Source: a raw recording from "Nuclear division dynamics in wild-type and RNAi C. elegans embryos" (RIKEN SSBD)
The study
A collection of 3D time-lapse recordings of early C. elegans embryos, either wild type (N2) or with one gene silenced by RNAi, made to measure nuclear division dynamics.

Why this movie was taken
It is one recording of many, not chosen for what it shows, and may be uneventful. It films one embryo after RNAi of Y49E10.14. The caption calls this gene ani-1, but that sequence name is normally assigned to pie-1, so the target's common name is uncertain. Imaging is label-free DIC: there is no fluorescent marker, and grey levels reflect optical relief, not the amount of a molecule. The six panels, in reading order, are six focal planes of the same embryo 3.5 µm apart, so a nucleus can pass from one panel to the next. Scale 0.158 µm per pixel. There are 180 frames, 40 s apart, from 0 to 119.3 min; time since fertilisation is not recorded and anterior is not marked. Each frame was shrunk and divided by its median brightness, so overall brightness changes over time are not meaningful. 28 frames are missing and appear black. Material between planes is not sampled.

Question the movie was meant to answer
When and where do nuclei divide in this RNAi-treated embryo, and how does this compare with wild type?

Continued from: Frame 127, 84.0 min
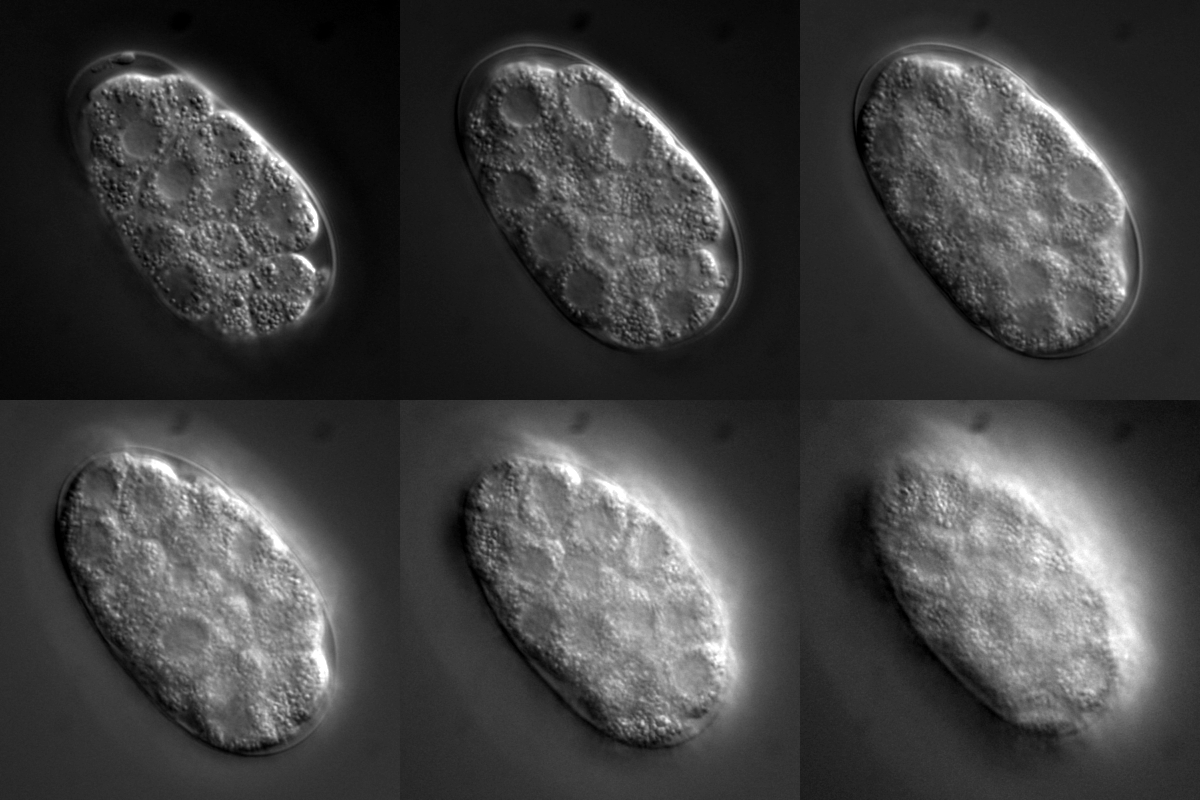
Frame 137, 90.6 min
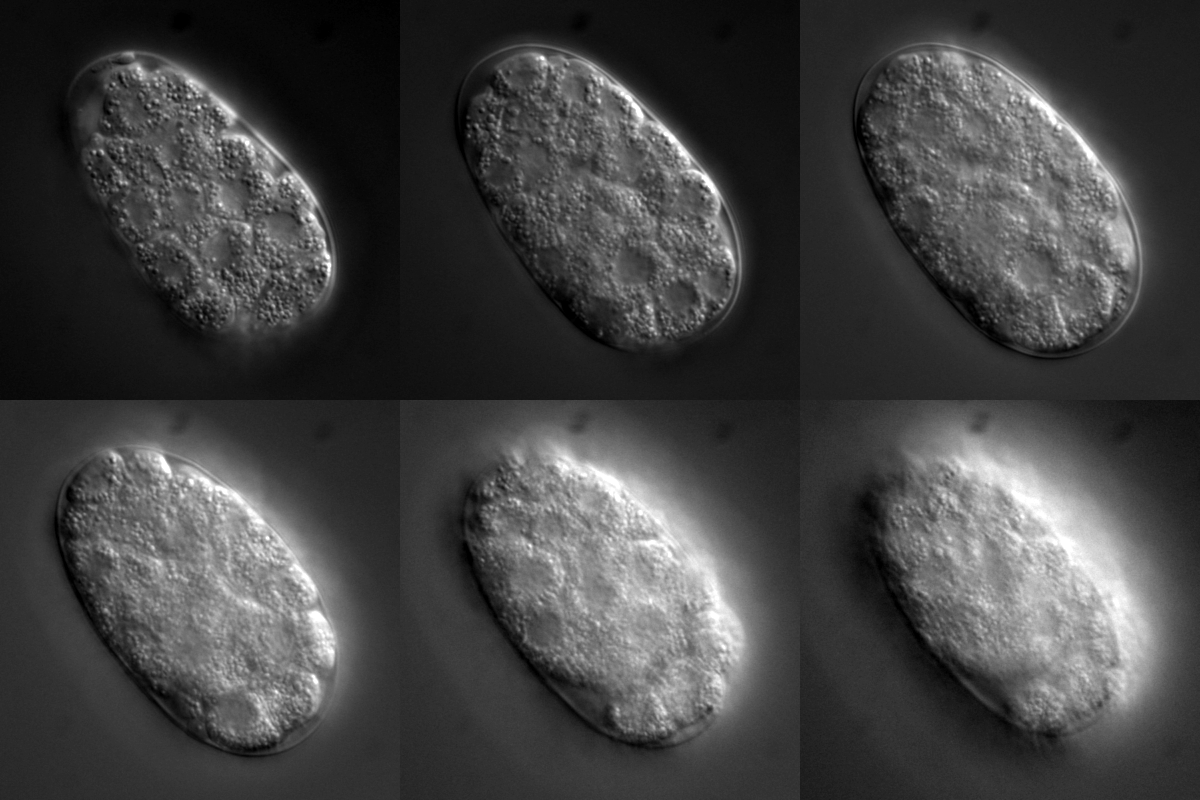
The AB cells are going through their next division round, as their large, sharp nuclei at 84.0 min predicted. Anterior nuclei remain outlined to about 86.0 min. Most are lost or blurred by 87.3-88.6 min as deep clefts separate bulging anterior cells, fitting envelope breakdown, anaphase and furrowing in quick succession. By 90.6 min the anterior consists of smaller, partly flattened cells with few distinct nuclei, probably early in envelope re-formation. The last AB round was near 63 min, so this cycle took about 24 min, a wild-type-like slowing. If all divisions finish, wild-type lineage counts predict roughly 44 cells.

The dorsal posterior cell, probably from C, has finished cleaving: its notch closes by 86.0 min, leaving a granule-free nucleus in the posterior lobe. New dorsal clefts in deeper planes by 89.3-90.6 min may mark another division there. Several posterior and deep ventral nuclei stay bounded, so the non-AB cells keep separate clocks. E ingression remains unresolved, and no nuclear defect is evident.

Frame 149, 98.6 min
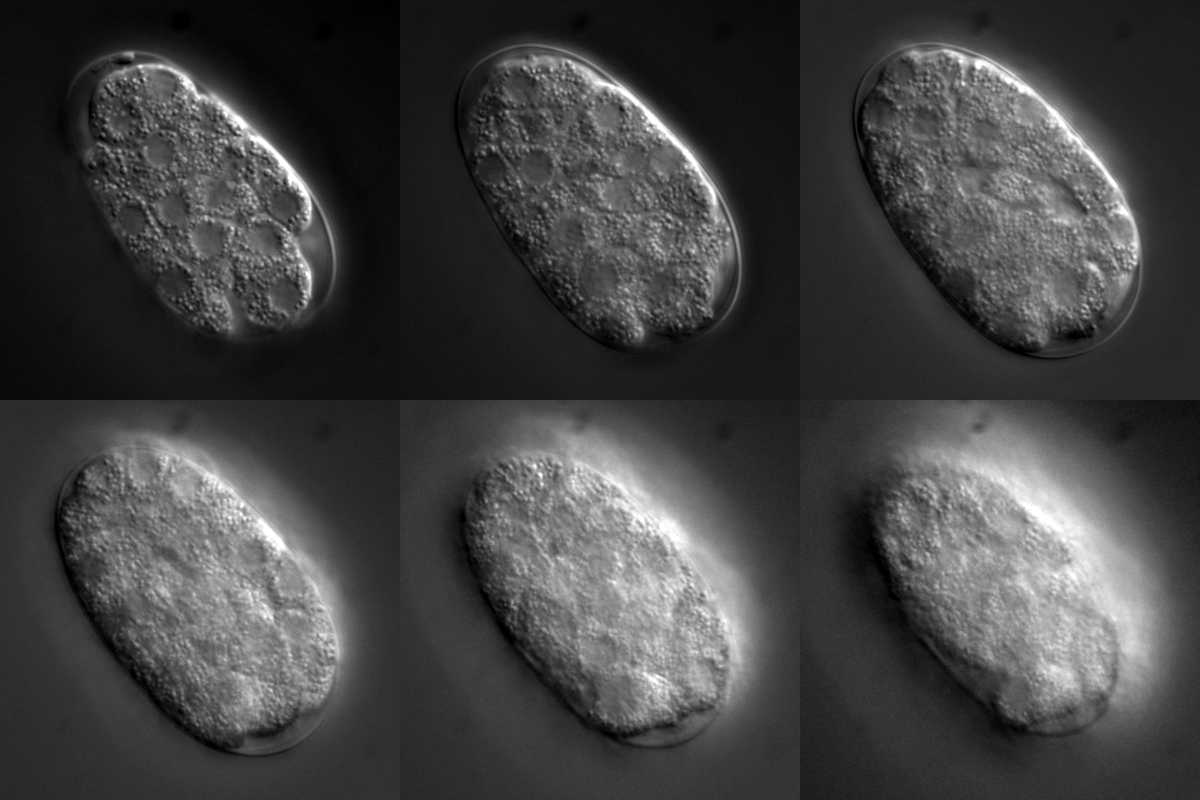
The AB descendants have completed their round and returned to interphase. Small, round, bounded nuclei now fill the anterior and shallow planes, many clear by 97.3 min, where few were distinct at 90.6 min. This supports the earlier reading of envelope re-formation, followed by nuclear growth through import.

Deep in the embryo, a non-AB cell is probably entering mitosis. Its large clear nucleus remains recognisable at 93.3 min and broadens by 97.3 min, but can no longer be identified in those planes at 98.6 min. Envelope breakdown would explain this, although rolling could also move it out of view. An MS descendant would fit, about 22 min after the presumed MS daughters divided; an E daughter is another possibility because its cycle is long.

Between 93.3 and 97.3 min, posterior cells pull apart at a deep cleft and fluid opens beneath the shell. One flanking cell has a bounded nucleus, so this may be repacking or follow an unseen division. E ingression remains unresolved; no nuclear defect is evident.

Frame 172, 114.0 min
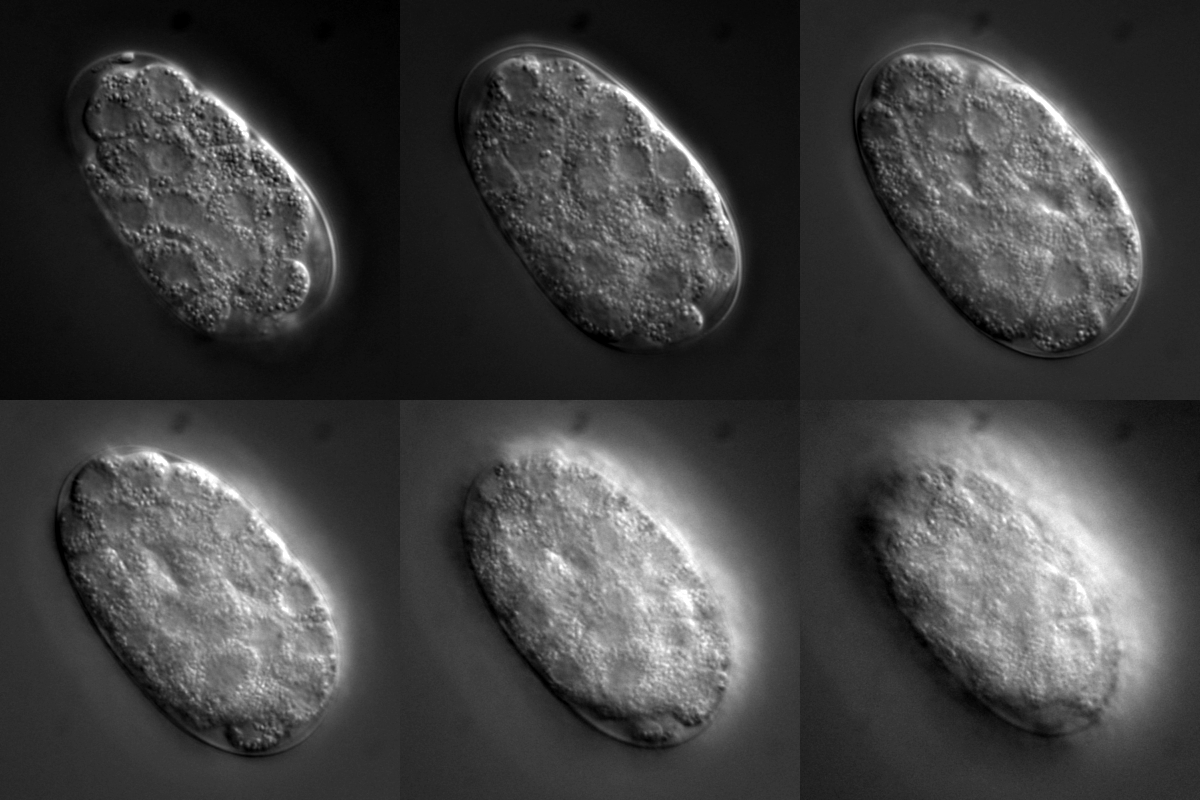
The AB descendants are entering their next division round, starting with the shallow cells. Their nuclei stay round and bounded, enlarging until about 108.6-111.3 min, which fits DNA replication and growth. By 114.0 min most shallow nuclei have become broad, diffuse clear zones and the anterior cells bulge between notches, fitting envelope breakdown and mitotic rounding, with some cells perhaps already in anaphase. About 26 min after the previous AB round, this continues the gradual, wild-type-like slowing. Many deeper cells, including a posterior group in the third plane, keep large bounded nuclei, so division is not synchronous.

The posterior dorsal cells are reshaping: their deep cleft closes around 106-108 min, elongated cells appear by 111.3 min, and by 114.0 min a small rounded lobe protrudes beneath the shell. A C-lineage division would fit the interval since 84 min, but no complete cleavage can be followed. Clefts between interior cells sharpen, perhaps from gastrulation or mitotic rounding; E ingression itself remains unresolved. No nuclear defect is evident.

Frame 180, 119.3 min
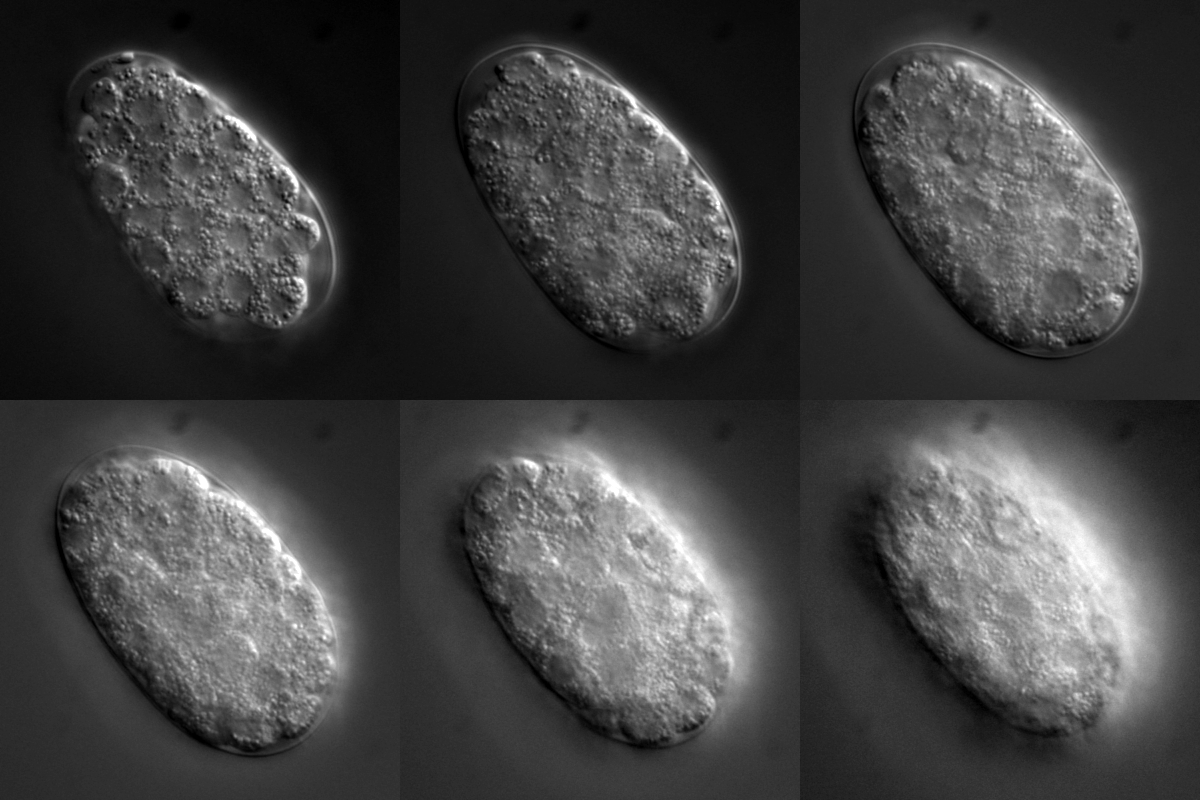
The AB descendants are finishing another division round, which would make 64 AB cells and, by wild-type lineage counts, an embryo of roughly 85-90 cells if all complete it. The shallow cells' broad, diffuse clear zones give way through 116.0-117.3 min to smaller, more numerous ones, which round up among tightly spaced cells by 119.3 min, fitting anaphase, cytokinesis and envelope re-formation. The cycle is about 28 min, continuing the gradual slowing.

The posterior dorsal lobe seen at 114.0 min persists and is joined by another beneath the shell by 117.3 min, with a deep notch between them. Mitotic rounding or recent cleavage is likely, but lineage is uncertain. Interior clefts open until 116.0 min have closed by 117.3 min, probably as cells repack. A large bounded nucleus remains in a deeper posterior cell, so lineages still keep separate clocks.

The knockdown therefore shows no obvious nuclear division defect. Fate changes expected from PIE-1 loss remain untestable here, and E ingression was never resolved.

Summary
The zygote turns maternal cytoplasm into cells through reductive mitoses: nuclei grow, lose their envelopes, separate on spindles and re-form. PAR polarity makes the divisions unequal and staggers their timing. At 0 min the pronuclei were already pressed together, and by 4.0 min a furrow was separating AB from P1. AB divided at about 17-19 min and P1 by 20.7 min, giving the four interphase nuclei at 27.3 min. ABa and ABp followed at about 32 min, EMS at 35 and P2 at 38, making eight cells by 40 min.

AB descendants then divided in waves near 47, 63, 87-88 and 115-117 min. Presumptive MS and E divided around 52-55 min, C at 57-58 and the germline cell P3 at 60. Nuclei became smaller and more numerous as each division shared the cytoplasm. Cells repeatedly rounded and bulged during mitosis and flattened together afterwards, probably as cortical tension rose and fell. By wild-type lineage counts, the embryo ended at roughly 85-90 cells.

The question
The movie answers it partly. Through about 24 cells, most nuclear divisions can be placed to within a few minutes: AB before P1 (17.3-20.7 min), then the AB pair, EMS and P2 (32-38 min), the four AB granddaughters (46.7 min), MS and E, C (57-58 min) and P3 (60.0 min), with posterior or ventral daughters where expected. One wild-type embryo of the same study, whose AB furrows within about a minute of this one, divides its AB cells, EMS, P2 and C at nearly the same movie times. The order, the unequal P1 and P2 divisions and the slowing AB waves therefore resemble wild type, with no obvious defect. After about 66 min, crowding, rolling, 3.5 µm plane spacing and missing frames leave many divisions grouped or tentatively assigned. With one embryo per condition, small timing changes, knockdown strength and target identity remain undetermined.

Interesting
1. P3 furrowed about 3 min after C here (60.0 min), whereas in that wild-type embryo P3 was still undivided 3 min after C and cleaved roughly 2 min later. PIE-1 normally keeps P2 from adopting EMS-like fates (PMC8131105), so faster germline-lineage cycling would be a plausible effect of losing it. Ordinary embryo-to-embryo variation could explain it equally well, so confidence is low. Timing C and P3 in many tagged-histone embryos with and without PIE-1, and scoring extra intestine later, would test it. The one-sided closure of AB's ring toward P1 at 19.3 min, which anillin depletion weakens in other work (PMC10709429), argues weakly against strong ANI-1 loss.

2. The AB cycle stayed near 15-16 min until the 63 min wave, then lengthened to about 24 and 28 min. Shrinking cells, titration of replication factors or Cdc25 loss could cause this. In wild type, AB cycle length scales with volume to about the power -0.27 (PMC4309120), so halving a cell would predict only a 1.2-fold rise against the 1.5-fold jump here. The slowing is fairly certain; its cause is a guess. Histone and PCNA reporters in embryos of altered size, with and without CHK-1, would separate S-phase from volume effects.

3. The embryo rolled around the AB and EMS divisions (30-35 min) and again near P2's cleavage (38.7-40 min). Skewing spindles or chiral cortical flow inside the shell could drive it. Such counter-rotating flows were found in dividing AB-lineage cells but not in P/EMS cells (PMC7394549), so the second roll may have another cause. Rotation is likely; its cause is uncertain. Tracking membranes, spindles and cortical myosin in uncompressed embryos, with spindle or flow perturbations, would test this.

